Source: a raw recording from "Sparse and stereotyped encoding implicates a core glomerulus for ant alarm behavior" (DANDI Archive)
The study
The authors image odour-evoked calcium signals in the antennal lobe, the brain's first smell centre, of living clonal raider ants (Ooceraea biroi), giving alarm pheromones, general odorants or paraffin oil (control). They ask how alarm pheromones are represented across glomeruli and how alike this is between individuals.

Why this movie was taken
It is one of many trials in the unilateral alarm pheromone set, not chosen for its content. A worker 98-104 days into adulthood (ObirOrco-QF2, 15xQUAS-GCaMP6s, ie1-DsRed) received 12% 4-methyl-3-hexanol from 2.3 to 7.3 s. GCaMP6s in olfactory sensory neuron axons brightens as calcium rises. Right antennal lobe; up is lateral, right is anterior, though the picture may be rotated or mirrored. Left: fluorescence. Right: rise over the first two volumes, black 0% or less to white +185%; falls are not shown. Two-photon maximum projection of 8 of 33 planes (35-140 µm deep, 15 µm apart), so depth is lost; 40 volumes, about 1.2 s apart, 0-47.18 s; 0.385 µm per pixel. Sideways shifts were corrected, depth drift and bleaching were not; movement can cause speckle, patches or bright edges on the right.

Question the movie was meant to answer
Does fluorescence in the antennal lobe change around the odour pulse, and if so where, when and for how long?

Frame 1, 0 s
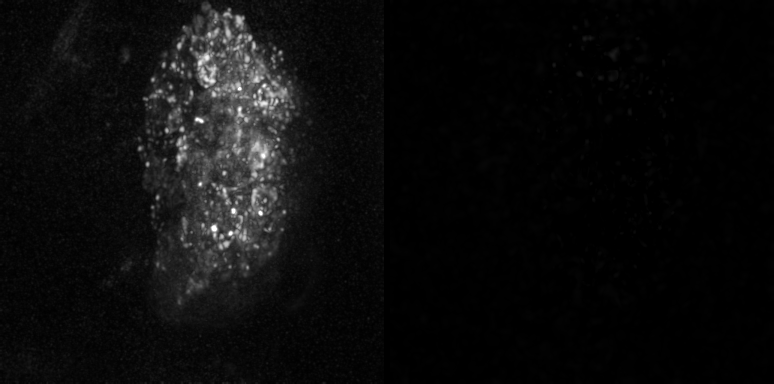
The right antennal lobe is at rest, about 2 s before the odour pulse is nominally given. Olfactory sensory neurons in the antenna each typically pair one odorant receptor with the co-receptor Orco. In insects generally, axons sharing a receptor converge on one glomerulus, where they drive projection neurons and local interneurons. Clonal raider ants have roughly 500 glomeruli (PMC11265976), so an odour's identity can be carried by which of them become active.

Here GCaMP6s sits in the Orco-expressing sensory axons, so the movie reports input to the lobe, not its output. When 4-methyl-3-hexanol binds its receptors, the neurons should fire, calcium should enter their terminals, and the matching glomeruli should brighten.

For now the axons show only resting fluorescence, which outlines an elongated lobe packed with bright puncta and a few ring-like profiles. The rings are probably axon terminals around glomerular rims, and the puncta perhaps varicosities or indicator clumps. This brightness mixes indicator amount, axon density and resting calcium, so it does not rank activity. The change map is nearly empty, partly because this volume helps define its own baseline; the faint specks, clearest toward the presumed lateral end, most likely reflect noise or slight movement.

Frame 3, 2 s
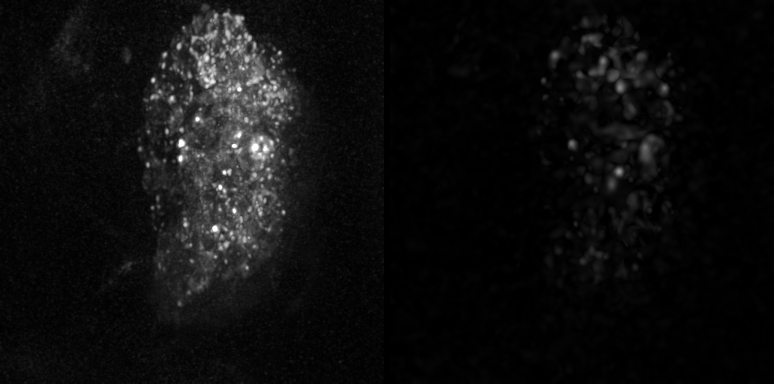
The lobe has probably shifted in depth just as the odour pulse is nominally switched on, and no axonal response can be recognised through that movement. Counting volumes, this one begins at about 2.4 s, within a fraction of a second of the switch, and the previous volume was nearly unchanged. Now the rises are scattered over most of the lobe, strongest in its presumed lateral half and along the anterior margin. In the resting image, the ring-like profile near the lateral end has lost its clear outline, and puncta have appeared, brightened or faded elsewhere.

Calcium entry could brighten terminals within one volume, but it would not readily redraw their anatomy; tissue moving through the widely spaced planes would. The cause of the shift is not shown. The same ant's trial with isopropanol has a similar shift in the same volume, so switching of the air stream or a coincidental muscle contraction is as plausible as a reaction to the pheromone, which may not have reached the antenna yet. The broader anterior patch lies where bright puncta have come into view, so it too is probably movement. Rises that keep a fixed, glomerulus-sized shape through the pulse and then fade would support a real response.

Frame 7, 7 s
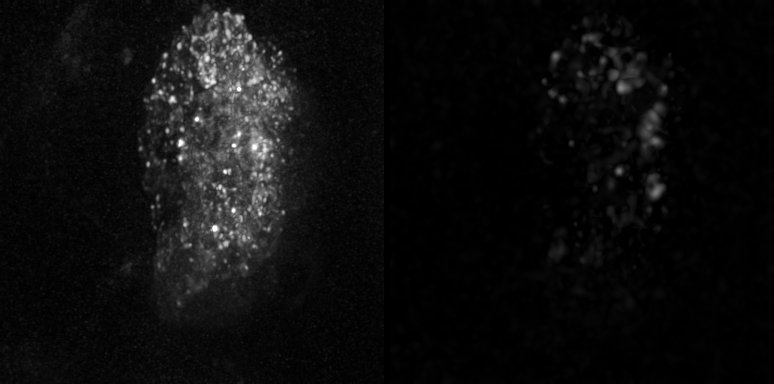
The sensory axons of a few anterior glomeruli are probably starting to gain calcium signal, about 5 s after the nominal start of the pulse. In the latest volume, starting at about 7.3 s, new compact rises of around 30% line the anterior margin, where most of the same sites had stayed below about 10% through the previous four volumes. The rest of the lobe hardly moved between the last two volumes, so displacement explains these rises poorly. In closely related work on this ant, the first five volumes of each trial served as baseline because responses had typically not begun (PMC11265976). A late start therefore fits the time the odour probably needs to reach the antenna.

The earlier rises look different. From the second to the sixth second, most of the same spots stayed raised, strongest near 4 s and weaker by 6 s as the lobe crept back toward its starting position. The broad anterior patch followed this course together with scattered puncta far from it, which suits a shared displacement better than calcium entering a few receptor-defined axon groups. A held displacement also keeps shapes fixed, so the test I proposed earlier is weaker than I implied. The new compact rises would be more convincing if they decayed while nearby anatomy held still.

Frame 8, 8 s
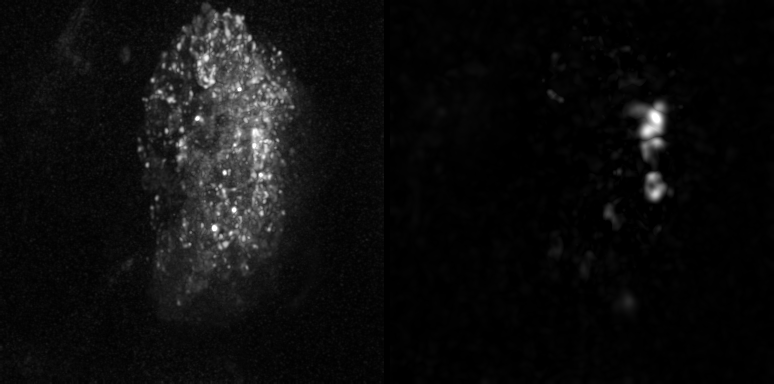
The lobe seems to have settled back near its resting position, and a localised response in sensory axons stands out along the anterior margin. The ring-like profile near the lateral end is distinct again and the scattered lateral rises have almost gone, yet the compact anterior rises have strengthened two- to threefold or more in one volume, the brightest reaching the top of the scale. Movement alone would not readily remove one set while boosting the other, so calcium entering a few glomeruli is now well supported. One forms a ring around a dimmer centre, as expected if terminals line a glomerular rim; fainter patches lie further medially and may be weaker input to other glomeruli.

This volume begins at about 8.5 s, after the nominal pulse. The odour probably reaches the antenna later than its nominal time; lingering odour, continued firing or slow GCaMP6s decay could also contribute. Onset falls between about 6 and 8.5 s, because these sites showed little before then even when the lobe lay in nearly the same position as in the previous volume, where they first rose.

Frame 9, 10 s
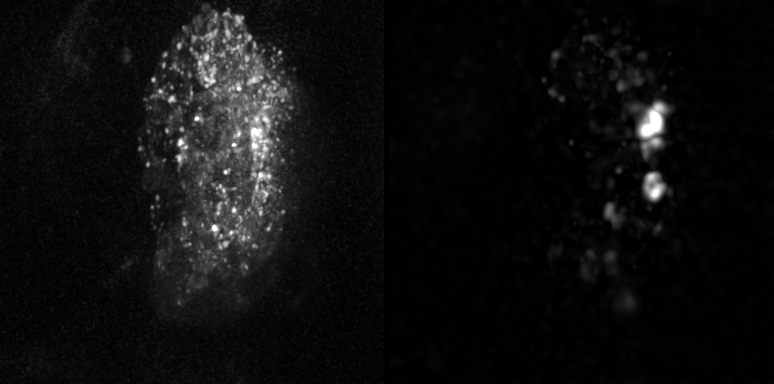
The sensory axons of the anterior glomeruli are still gaining calcium signal about 2.4 s after the nominal end of the pulse (this volume starts near 9.7 s). More of the lateral cluster now reaches the top of the scale, and the separate ring further medially has brightened by about half, with its rim nearing or reaching the top around the same dim centre. Both keep their outlines and the dark seam within the cluster, which strengthens the case for axon input to a few glomeruli. Weaker patches further medially strengthen with them, so a few more glomeruli may be receiving slight input.

Slow GCaMP6s decay, which I offered last time, cannot alone make a signal climb. Late arrival of the odour at the antenna is the simplest explanation, since the response itself began about 5 s after the nominal start. Lingering odour or continued firing may add to it, and a small depth shift could also bring active terminals into better focus.

The faint extension on the cluster's posterior side has lost some of its brightness while its neighbours rose, so it may be a different glomerulus or residual movement. Weak patches have also returned in the lateral lobe, where the ring-like profile looks less distinct; slight movement probably explains these, but weak, broader input remains possible.

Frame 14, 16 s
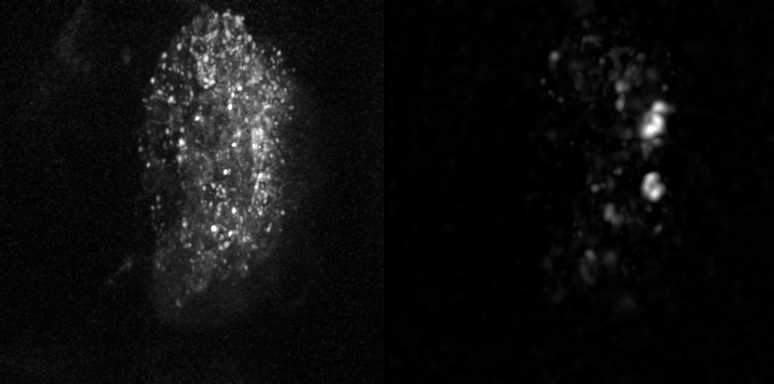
The sensory axons of the anterior glomeruli have passed their strongest visible response and are now slowly losing calcium signal. The lateral cluster stays near the top of the scale until about 12 s, which may hide its true peak, then its saturated core shrinks. The neighbour just medial to the dark seam fades more fully, while the separate ring dims only slightly and keeps its rim. Most surrounding anatomy holds still, so this meets my earlier test for calcium rather than movement.

This volume begins near 15.7 s, about 8 s after the pulse. GCaMP6s usually decays within a few seconds, so the indicator alone probably cannot sustain such signal; lingering odour, continued firing or slow calcium clearance could. Bleaching may add to the decline, but would not readily explain its unevenness.

Weak medial patches also fade, perhaps as smaller responses end. A small rise posterior to the cluster strengthens instead, where puncta also brighten in the resting image, so slight depth drift is likelier there than late recruitment.

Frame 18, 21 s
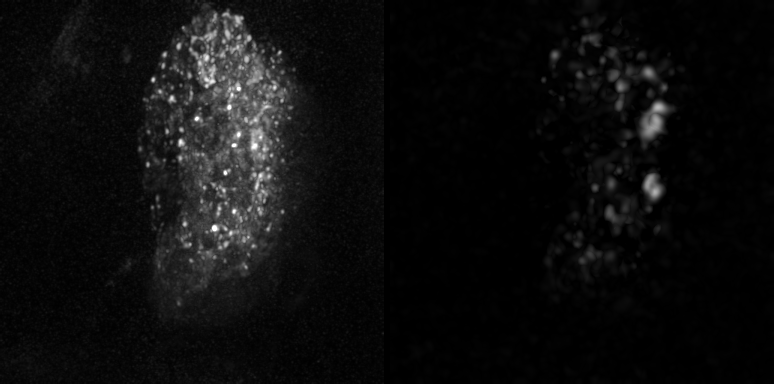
The sensory axons of the anterior glomeruli keep losing calcium signal, yet much of the response outlasts the pulse by about 13 s (this volume starts near 20.6 s). The lateral cluster falls from near the top of the scale to mid-range. Its largest member dims most, showing a darker cleft, while the small lobe at its lateral tip fades less and now nearly matches it. Different rates suggest separate glomeruli, probably fed by neurons with different receptors. The separate ring dims more gradually and keeps its rim. This slow decline fits waning receptor drive or slow calcium clearance.

Weak rises spread across the lateral and medial lobe meanwhile, including a compact one just lateral to the cluster that grows from about 18 s. Some resting puncta fade or appear over the same seconds, so slow depth drift probably explains most of this spread and may exaggerate the anterior decline. Late activity in the compact lateral spot remains possible but is unproven.

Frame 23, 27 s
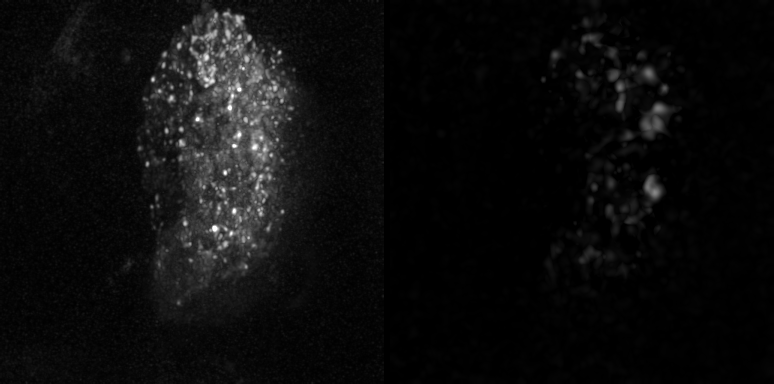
The sensory axons of the anterior glomeruli keep losing calcium signal, still without returning to baseline about 19 s after the pulse (this volume starts near 26.6 s). The lateral cluster fades fairly steadily, whereas the separate ring holds until about 24 s and then dims. The ring, weaker than the cluster earlier, is now at least as bright. Its more persistent signal could reflect longer receptor drive or slower calcium clearance in that axon group, although uneven depth drift could also alter the ratio.

The compact rise lateral to the cluster, and the short chain of puncta behind it, barely decline. Their late growth and plateau do not follow the cluster's decay, so drift remains likelier there than a response to the pulse. Between the cluster and ring, faint streaks appear from about 24 s and change shape from volume to volume. They are probably fibres or glomerular borders shifting through the imaging planes, not newly recruited glomeruli.

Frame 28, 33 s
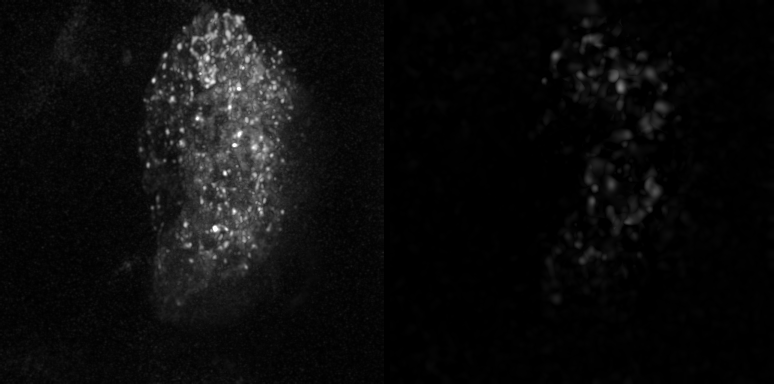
The sensory axons of the anterior glomeruli have now lost most of their odour-linked calcium signal, about 25 s after the nominal end of the pulse (this volume starts near 32.7 s). The lateral cluster dims and keeps its dark clefts. The separate ring dims alongside it, both losing roughly half of the rise they had at 27 s, and the ring also loses part of its outline. It remains about as bright as the cluster, so it has kept the edge gained by its slower fading, as expected if receptor drive or calcium clearance is slower in that axon group. Both are now hardly brighter than the unrelated puncta around them, so the moment they reach baseline cannot be read reliably.

The compact rise lateral to the cluster also fades by roughly 40%, which weakens my argument that it was a plateau, although drift can fade a spot as well as create one. Posterior and medial to the ring, weak rises strengthen into a loose arc, and a diffuse patch near 30-31 s comes and goes. With the resting lateral ring-like profile also blurring, slow depth drift is the likelier cause than new axon input.

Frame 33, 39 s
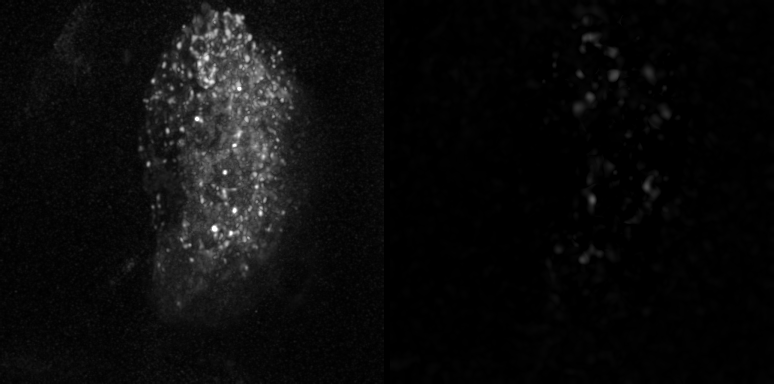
The lobe probably shifts abruptly in depth, back toward its starting position, in the volume beginning near 38.7 s, removing most of the remaining apparent rises at once. Until then the weak rises hardly decline overall. The cluster and separate ring break into beads, the arc medial to the cluster varies from volume to volume, and a new patch appears posterior to the cluster from about 36 s. Nearly all of these then dim together as the lateral ring-like profile sharpens and a punctum appears in the medial lobe.

Sensory axons carrying different receptors would not readily stop responding within the same volume so long after the pulse, and bleaching is gradual. This supports drift as the source of most late rises, including the arc.

Only faint fragments of the cluster and ring survive, about 31 s after the pulse. If the lobe is indeed near its baseline position, little odour-driven calcium remains in these axons, though the fragments could be either residual response or misalignment.

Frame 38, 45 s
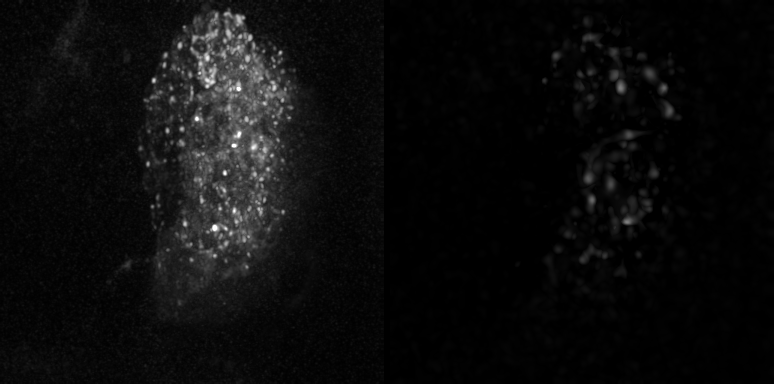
The lobe has probably slipped out of its near-baseline position again, so the weak rises returning now are unlikely to be renewed odour input. They reappear together in the very next volume, at about 39.9 s, in much the same places as before: scattered lateral spots, the arc, and beads around its medial end. They then persist until this volume (starting near 44.8 s), while the lateral ring-like profile loses clarity and puncta change in the resting image.

With no second pulse given, sensory axons carrying many different receptors would hardly fall silent for one volume and resume together. This reversal strengthens the case that displacement produced most late rises. The curved streak between the lateral and medial rises fades and sharpens again, as a fibre or glomerular border moving through focus would.

A compact rise near the former cluster brightens only in the latest volume, so it is not evidence of reactivation. Any remaining response in the cluster and ring is now too small to separate from movement, so the response's end cannot be timed precisely.

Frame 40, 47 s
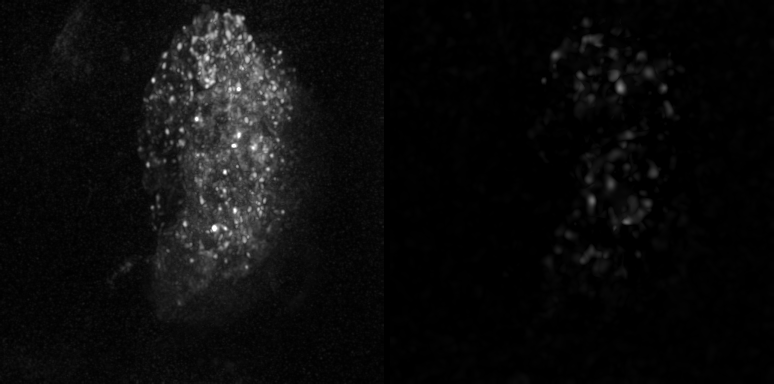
The sensory axons show no renewed odour response as the recording ends, about 40 s after the nominal end of the pulse (the last volume starts near 47.2 s). The compact rise beside the former anterior cluster that brightened at 45 s dims over two volumes, so that brightening was not the start of reactivation. The curved streak weakens and changes shape but remains, and lateral spots and several medial beads hold. Such uneven change among fixed structures suits a small further shift through the imaging planes, with the lobe probably still displaced.

Across the trial, the best-supported event is calcium entry into sensory axons of a few anterior glomeruli, first seen at about 7.3 s, strongest around 10-12 s and mostly lost by about 33 s. Later drift hides the exact end. In this ant's second trial with the same odour, where the lobe barely moved early on, the same cluster and ring brighten from the same volume, so the pattern and its late start are repeatable. Its isopropanol trial shows no comparable response there, although heavy movement could hide a weak one. Selectivity for 4-methyl-3-hexanol would still need more odours and the paraffin-oil control.

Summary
Olfactory sensory neurons carry odour signals from the antenna to the antennal lobe, where axons sharing a receptor typically converge on one glomerulus. GCaMP6s reports calcium in these axons, so the movie shows input to the lobe, not its output.

At 0 s the axons showed only resting signal. From about 2.4 s, as the pulse nominally began, the lobe probably shifted in depth, producing scattered apparent rises. Compact rises appeared along the anterior margin at about 7.3 s, where most of the same sites had stayed nearly flat until then. By 8.5 s, with the lobe near its resting position, they stood out as a lateral cluster and a separate, more medial ring, so sensory axons drove a few glomeruli; weaker patches further medially probably received slight input. Their calcium signal was strongest around 10-12 s, then declined unevenly and was mostly lost by about 33 s.

Weaker rises elsewhere spread from about 18-20 s. Most vanished together at 38.7 s and returned in the next volume, as expected from movement rather than new odour input.

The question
Yes: fluorescence changes after the pulse begins. A few neighbouring glomeruli on the anterior margin brighten strongly while most of the lobe does not convincingly respond. The 8 s frame shows this best; the 7 s frame shows the start, the 10 s frame further strengthening, and those at 16, 21 and 33 s the decline.

The response begins between about 6 and 8.5 s and persists for roughly 25 s. Movement does not explain this late start: the same ant's repeat trial, with little early movement, and trials in two other ants also first respond at about 7.3 s. Odour probably takes several seconds to reach the antenna, as related work, which treats the first five volumes as baseline, suggests (PMC11265976). The peak is clipped by the top of the scale and the end is blurred by drift (27-47 s frames). Falls are not displayed, and projection may merge glomeruli, so their number is uncertain.

The repeat reproduces the cluster and ring, and the same ant's isopropanol trial shows no comparable response, though it moved heavily. This supports an odour-evoked response; a paraffin-oil trial is still needed to exclude the solvent or air stream.

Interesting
1. The axon signal climbed after the nominal pulse and faded unevenly: the member just medial to the seam halved in about 4 s, the main cluster in about 7 s and the ring in about 8-9 s. The repeat trial shows the same order, which argues against drift. Receptors may differ in sensitivity to lingering odour, or axons in calcium clearance. I am fairly confident of the slow, unequal decay, less of its cause. Measuring odour delivery and varying pulse length would test this.

2. Some active glomeruli looked like rings around dim centres. Sensory terminals may line the rim, leaving the core to other neurons. The shape is clear at 8 s and recurs in the repeat, but its interpretation is only moderately likely. Full depth stacks with labelled sensory and projection neurons would show it.

3. The lobe shifted within a fraction of a second of the nominal odour onset, about 5 s before the axons responded. A reaction to the pheromone is therefore unlikely. The same ant moved similarly in its isopropanol trial but not in the repeat, so air switching or coincidence is likelier. Confidence is low; filming the ant across odour, paraffin-oil and air-only trials would separate these.

